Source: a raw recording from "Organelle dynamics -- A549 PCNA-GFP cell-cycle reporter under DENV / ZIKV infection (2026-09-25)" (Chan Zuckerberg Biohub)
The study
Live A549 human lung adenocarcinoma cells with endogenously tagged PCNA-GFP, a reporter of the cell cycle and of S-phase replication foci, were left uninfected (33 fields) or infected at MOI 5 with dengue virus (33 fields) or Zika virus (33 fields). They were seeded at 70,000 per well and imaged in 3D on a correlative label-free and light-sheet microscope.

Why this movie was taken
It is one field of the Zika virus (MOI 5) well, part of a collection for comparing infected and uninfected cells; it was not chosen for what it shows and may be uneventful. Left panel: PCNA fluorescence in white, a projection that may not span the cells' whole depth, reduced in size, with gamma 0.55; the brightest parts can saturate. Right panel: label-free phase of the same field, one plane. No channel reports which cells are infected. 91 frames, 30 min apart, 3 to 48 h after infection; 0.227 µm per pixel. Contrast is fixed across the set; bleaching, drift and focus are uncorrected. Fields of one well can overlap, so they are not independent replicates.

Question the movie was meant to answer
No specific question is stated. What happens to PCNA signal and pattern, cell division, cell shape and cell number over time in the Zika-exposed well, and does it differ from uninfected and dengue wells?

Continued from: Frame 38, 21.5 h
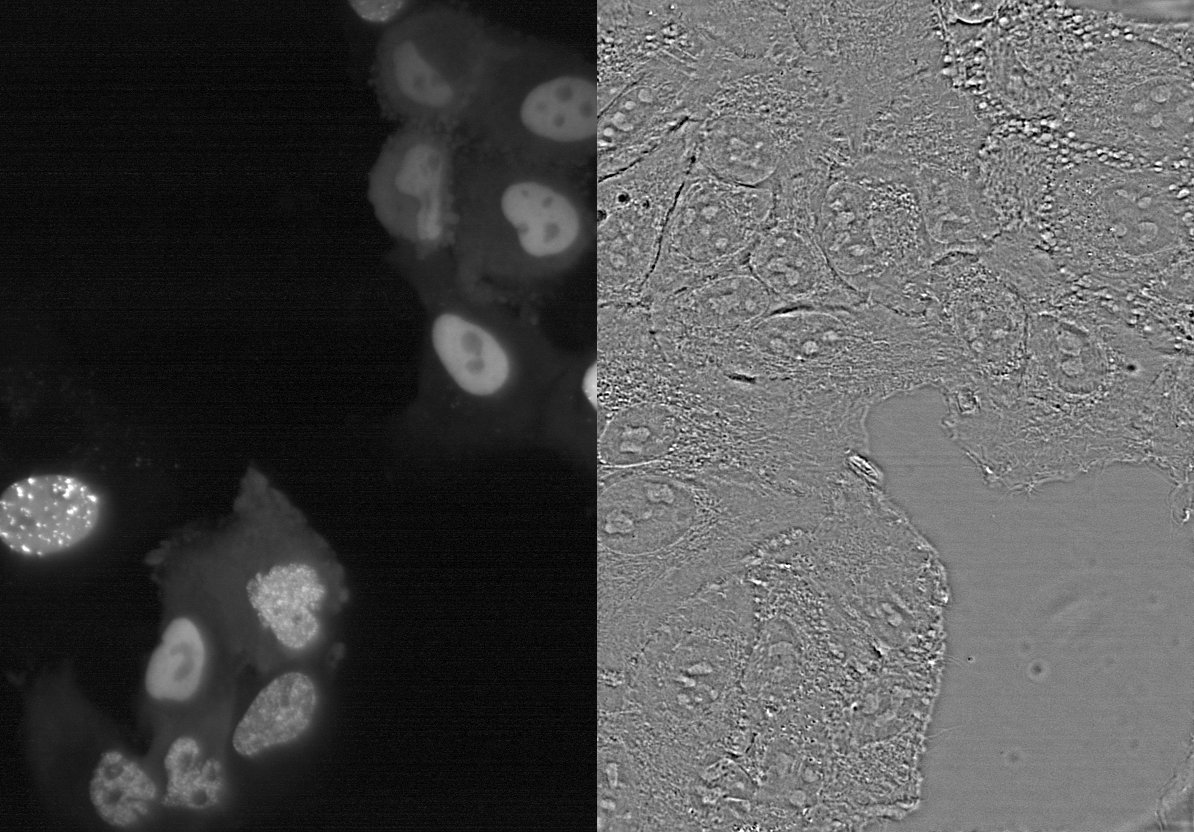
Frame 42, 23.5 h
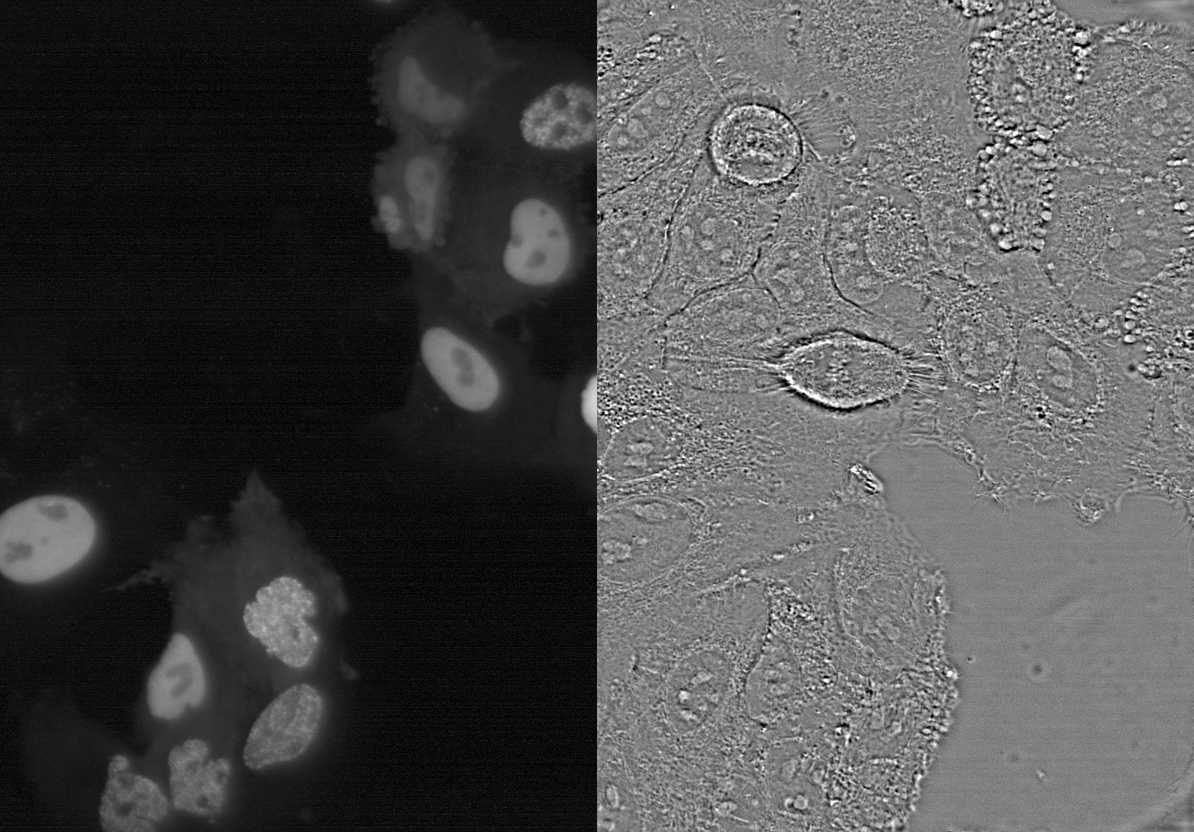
The far left nucleus has finished replicating its DNA and entered G2. Its bright late-S clusters were gone by 22 h, replaced by brighter diffuse PCNA and a few fading specks, as expected when clamps unload into the nucleoplasm. Its S phase therefore lasted about 15 h.

One right-edge daughter formed foci by 22.5 h, so it probably entered S after a G1 of about 7 h; its sister remains smooth. Mitotic entry also continues among untagged cells. Two round up between 23 and 23.5 h, held by retraction fibres, and the lens-shaped one has a central band that is probably a metaphase plate.

The two dim daughters from the 18 h division are faring differently. Their nuclei still barely exceed the cytoplasm 5 h later, one has a separate PCNA-bright patch, and their borders are heavily beaded. Faulty nuclear reassembly or stress is possible, but neither cell is clearly dying, and infection is unproven.

The lobed nucleus and three lower daughters keep replicating.

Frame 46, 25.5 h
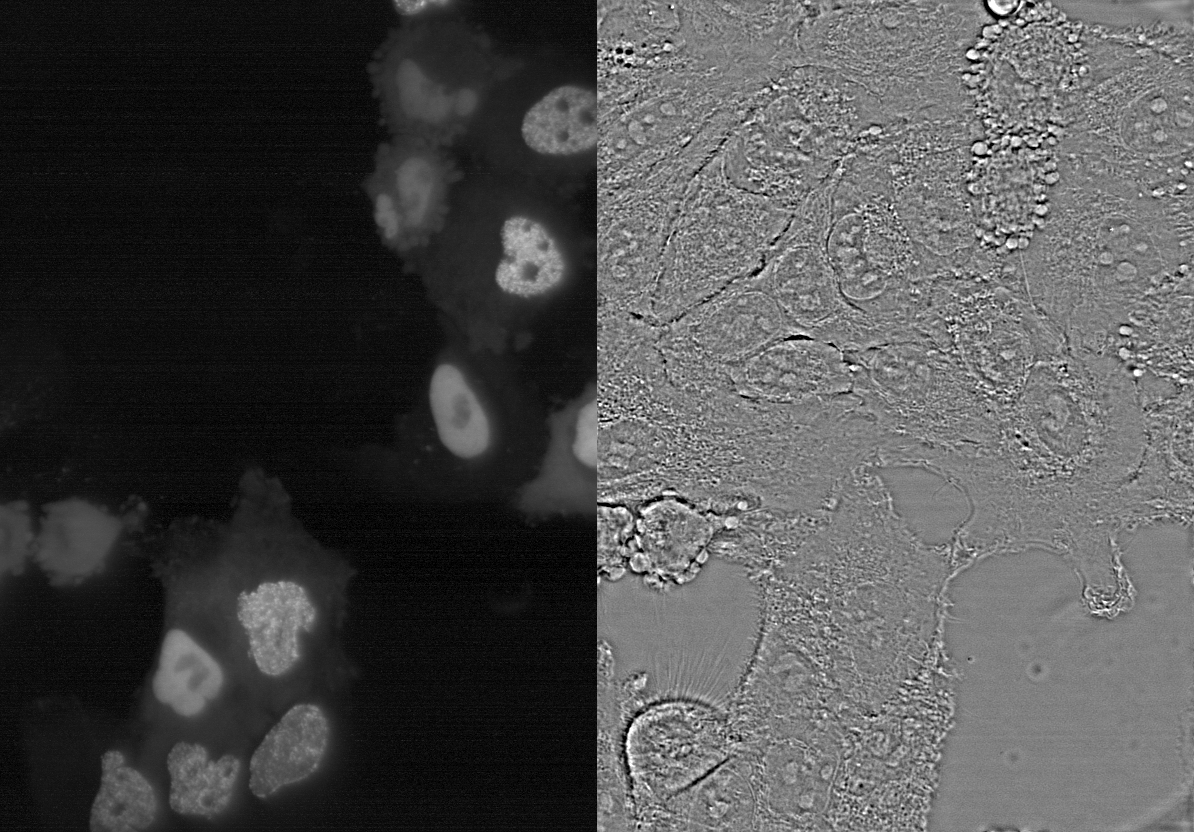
The far left cell has gone from G2 through nuclear division, after a G2 of only about 3 h. At 25 h its nucleus is still bounded, but its nucleoli are fading, consistent with prophase. By 25.5 h its PCNA is dispersed through two small, blebbing bodies, so breakdown, anaphase and at least the start of cytokinesis probably fit within about 30 min. Even after its long 15 h S phase, this cell met no lasting G2 block. As it retracts, and an untagged neighbour rounds up, probably for mitosis, a fibre-fringed gap opens between them.

The second right-edge daughter formed coarse foci by 24 h, then finer ones, giving it a G1 of about 8.5 h, slightly longer than its sister's. The two rounded untagged cells have divided and re-spread.

The two dim daughters still have poorly distinguished nuclei 7 h after division, and their borders remain beaded with rounded blebs, strengthening the case for a lasting nuclear import or reassembly defect or stress. They remain attached; death is not established. Near them an untagged cell has a crescent nucleus bent around a granular cytoplasmic zone at 24 h, which could be reorganised ER, another inclusion or an overlapping cell.

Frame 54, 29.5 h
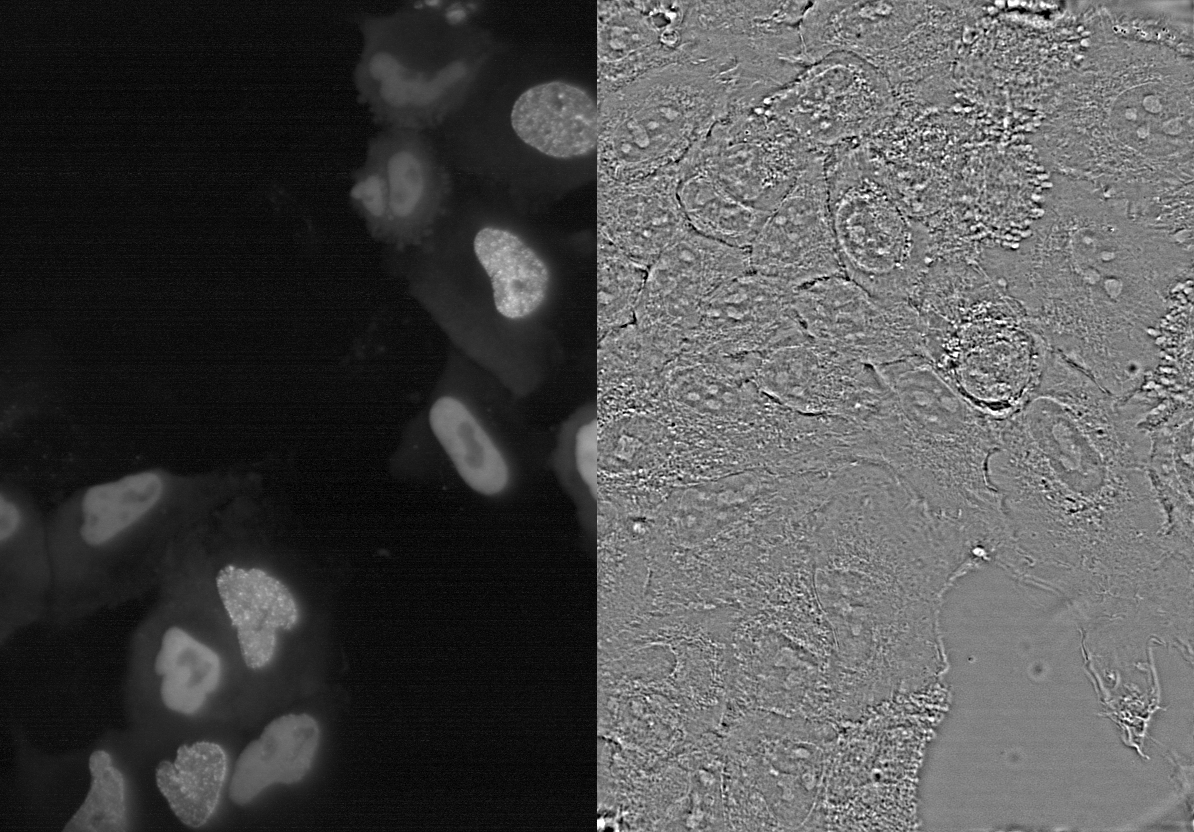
The far-left daughters have rebuilt nuclei promptly and entered probable G1. Their bodies re-spread by 26 h, and PCNA stands out in their nuclei by 27 h, while the sheet closes the gap their retraction opened. This makes the two dim daughters more clearly abnormal: 11 h after division they have a faint crescent nucleus and an oval one with a separate patch, perhaps a micronucleus. Those nuclei are now better outlined, so some re-import or reassembly continues.

The rightmost of the four sisters' daughters, which began replicating by 15 h, lost its foci by about 27 h and is probably in G2 after an S phase of about 12 h. The lobed nucleus is still replicating after 16.5 h.

Untagged cells keep dividing: the rounded neighbour of the far-left cell is two bodies by 26 h, one central cell rounds at 26 h and two more at 27 h, and all are flat by 27.5 h. At the upper edge, a tagged nucleus gives way by 26–27 h to bright PCNA fragments beside a refractile clump, probably apoptosis. It is probably the upper middle nucleus, which drifted to that edge still carrying foci at 23 h, at least 20 h into S. Infection need not be the cause.

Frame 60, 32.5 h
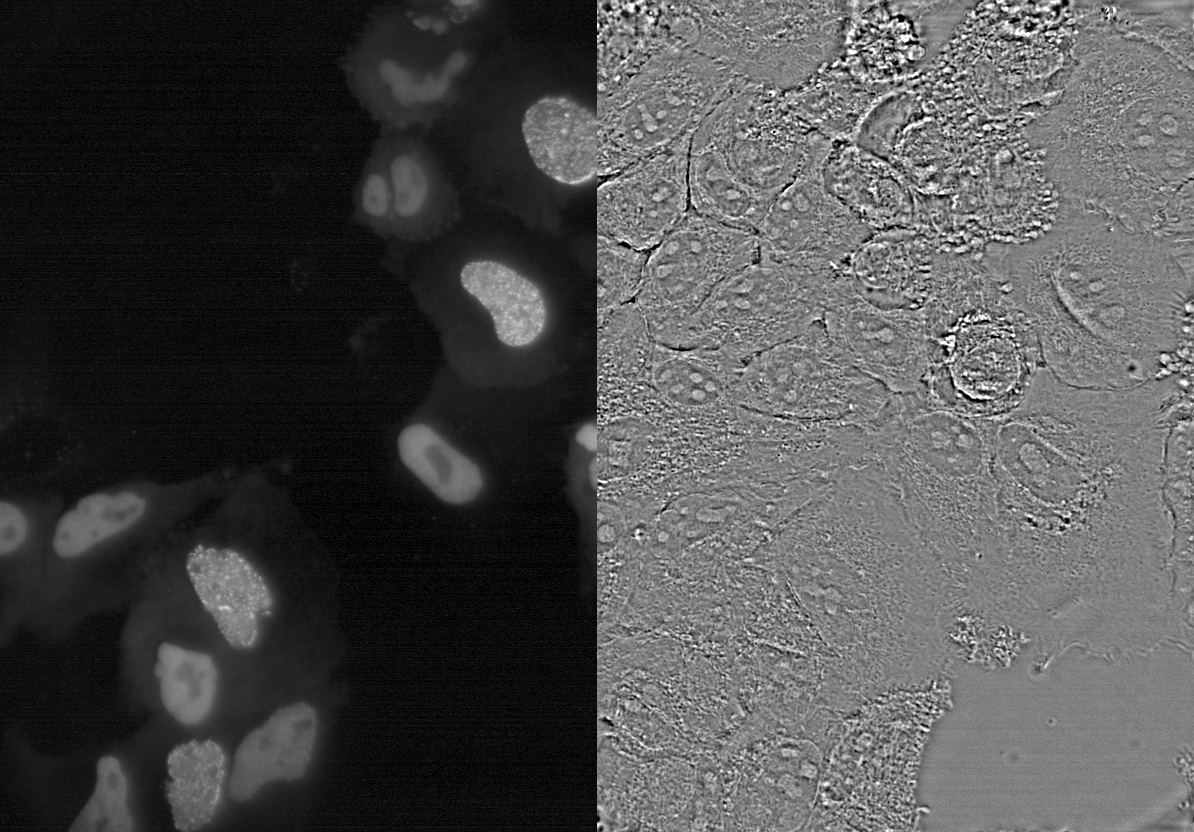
Cells still divide at 32.5 h: an untagged cell beside the two dim daughters rounds up by 30.5 h, splits by 31.5 h and is re-spreading by 32.5 h. Next to it those daughters stay abnormal. In one, the separate patch has become a rounded second nucleus, so an envelope probably formed around missegregated chromatin; the other keeps its crescent.

The lobed nucleus is still replicating about 19.5 h after its foci appeared, one of the longest S phases here, with brighter spots collecting along its rim as in later S. Among the four sisters' daughters, the rightmost stays smooth after about 5.5 h in probable G2, longer than earlier cells spent there. The lower left lost its faint texture by about 30 h, some 10 h after its foci appeared, so it has probably also reached G2.

A second untagged cell stays rounded and granular throughout without dividing. Its ring-like outline encloses a granular zone, and with no sign of a metaphase plate this suggests stress or an inclusion rather than mitotic arrest. PCNA fragments and refractile clumps persist at the upper edge, consistent with apoptosis, but infection is unproven.

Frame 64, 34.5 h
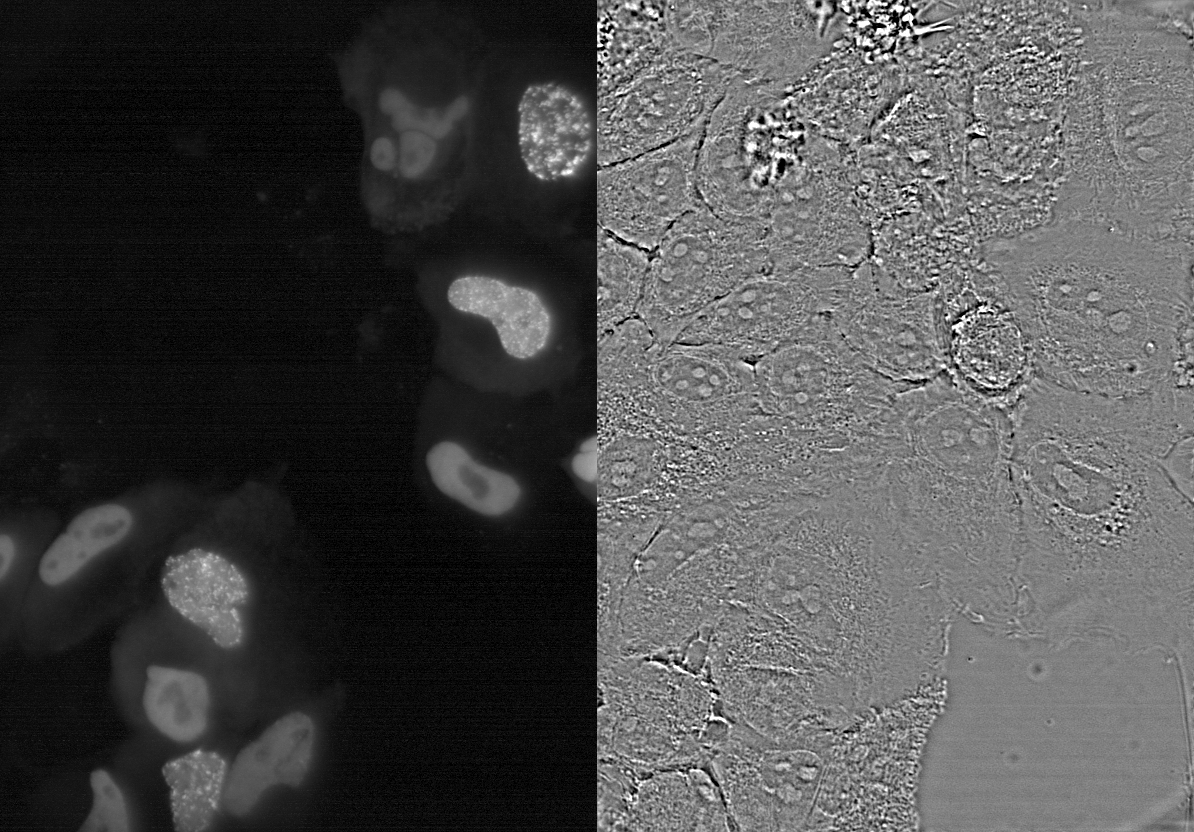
The two abnormal daughters from the 18 h division have drawn together. Between 32.5 and 33.5 h the neck separating them widens, and by 34.5 h the crescent nucleus abuts the oval one and its small companion inside what looks like one continuous PCNA-containing cytoplasm. Incomplete cytokinesis that has regressed would explain this, leaving one multinucleate cell, but overlap or fusion of separate cells is possible.

The replicating nucleus at the upper right edge, the upper of the right-edge daughters, advances into late S. Its fine foci give way by 33.5–34 h to fewer, brighter clusters at the rim and interior, as expected when heterochromatin is copied. Its sister below, the kidney-shaped nucleus, keeps finer foci, so the two are out of step. The lobed nucleus is still replicating after about 21.5 h, and the rightmost of the four daughters remains smooth.

Death is no longer confined to the edge. In the untagged group, a granular body cupped by a crescent nucleus starts to bleb at 33.5 h and is a cluster of refractile fragments by 34 h, probably apoptosis, either of that cell or of one lying on or inside it. PCNA-bright fragments beside a refractile body near the late-S nucleus at 33 h are gone by 33.5 h, probably mobile remnants. The rounded granular cell still has not divided.

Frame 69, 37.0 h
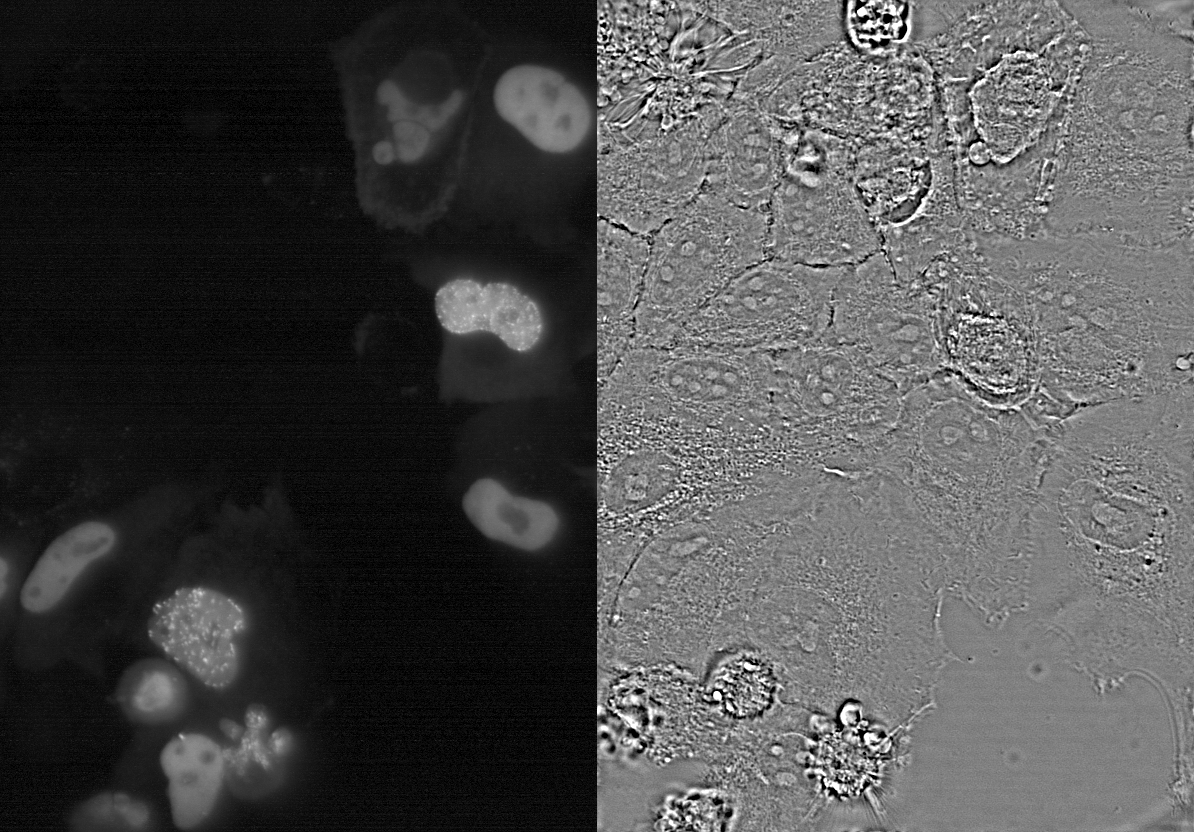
Several cells now contract or break up within about 2 h, the strongest sign of damage so far, and they include three of the four daughters born at 10.5 h. The one that never formed foci shrinks from 35 h, 24 h after its birth, while its cell turns granular and blebs; PCNA stays concentrated centrally for 2 h without division, favouring dying over mitosis. The rightmost, smooth in probable G2 for almost 10 h, abruptly rounds between 36.5 and 37 h into PCNA-bright blebs, probably apoptosis. The lower left, smooth for about 6 h, breaks into a ragged PCNA-bright mass at the field edge by 36.5 h. An untagged neighbour also rounds, and an upper-left cell retracts on fibres. Virus could drive this, but infection is unmarked.

Replication still finishes elsewhere: the upper right nucleus clears its clusters by 35.5 h after about 13 h in S, and the fourth daughter clears by 37 h after about 16 h. The lobed nucleus continues, 24 h in.

The multinucleate cell's crescent wraps a round, PCNA-poor zone with a sharpening granular border. The granular cell shows a similar zone, so its apparent nuclear outline may instead be an inclusion. In Vero cells Zika builds large perinuclear replication factories (PMC5915449); that is only a possibility here, as is one cell lying inside another.

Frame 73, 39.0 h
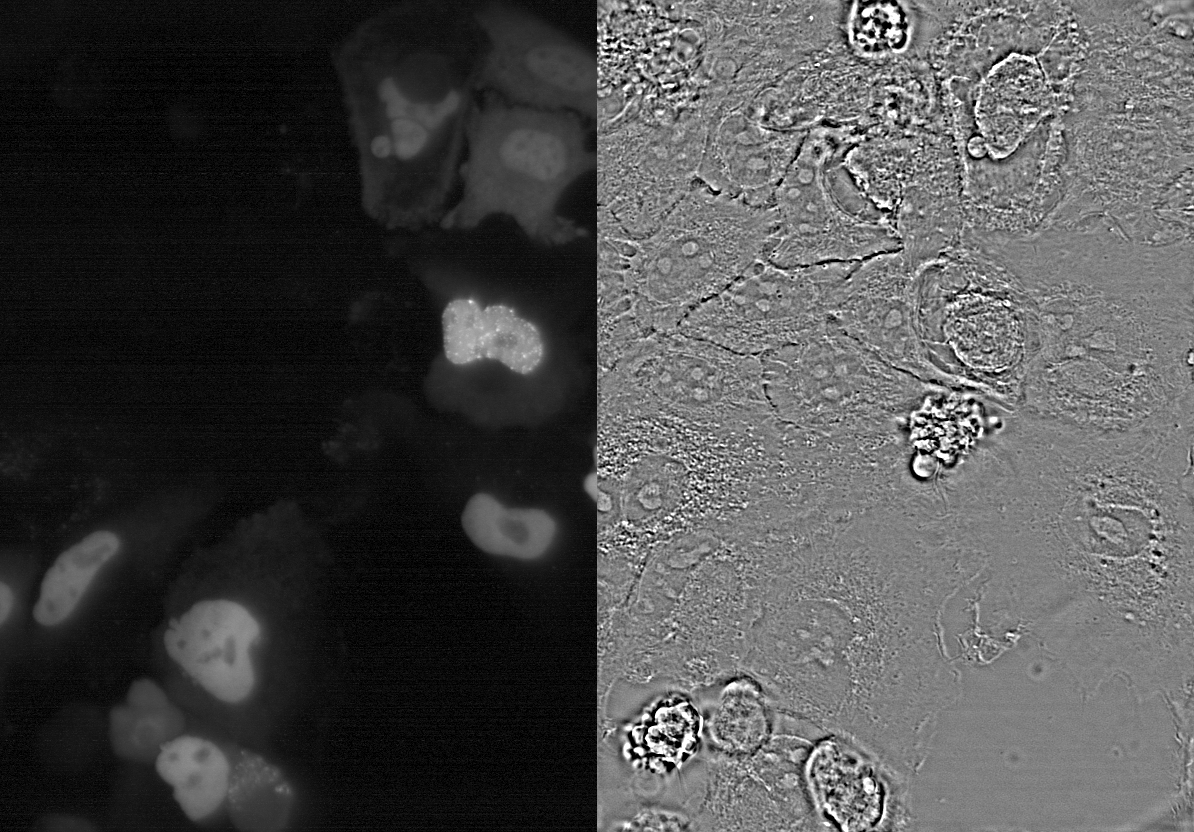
The field is doing two things at once: some cells finish the cycle while others die. The upper right cell, smooth in probable G2 since 35.5 h, rounds by 38 h with PCNA dispersed and a dark central bar, probably the metaphase plate excluding it. Two daughters are pinching apart at 38.5 h, then re-spread with nuclei already re-importing PCNA by 39 h, so mitosis runs at normal speed. The lobed nucleus, large and low in the field, gathers its foci into fewer bright clusters at 38 h, is almost clear by 38.5 h and smooth by 39 h, so late S has given way to G2. Its S phase lasted about 25.5 h, the longest followed from start to finish here; abnormal DNA content after a faulty mitosis or replication stress could explain that, and virus is not required.

An untagged cell below the granular one, flat at 38 h, is a blebbing ball by 38.5 h, probably apoptosis. In the lower cluster, the condensed nucleus loses its PCNA contrast and the fragmented neighbour dims inside a smoother body, supporting death, perhaps with membranes now leaking. The PCNA-poor zones persist in the multinucleate and granular cells, and the kidney-shaped nucleus still carries foci after 15 h. Without an infection marker, virus remains one possible cause.

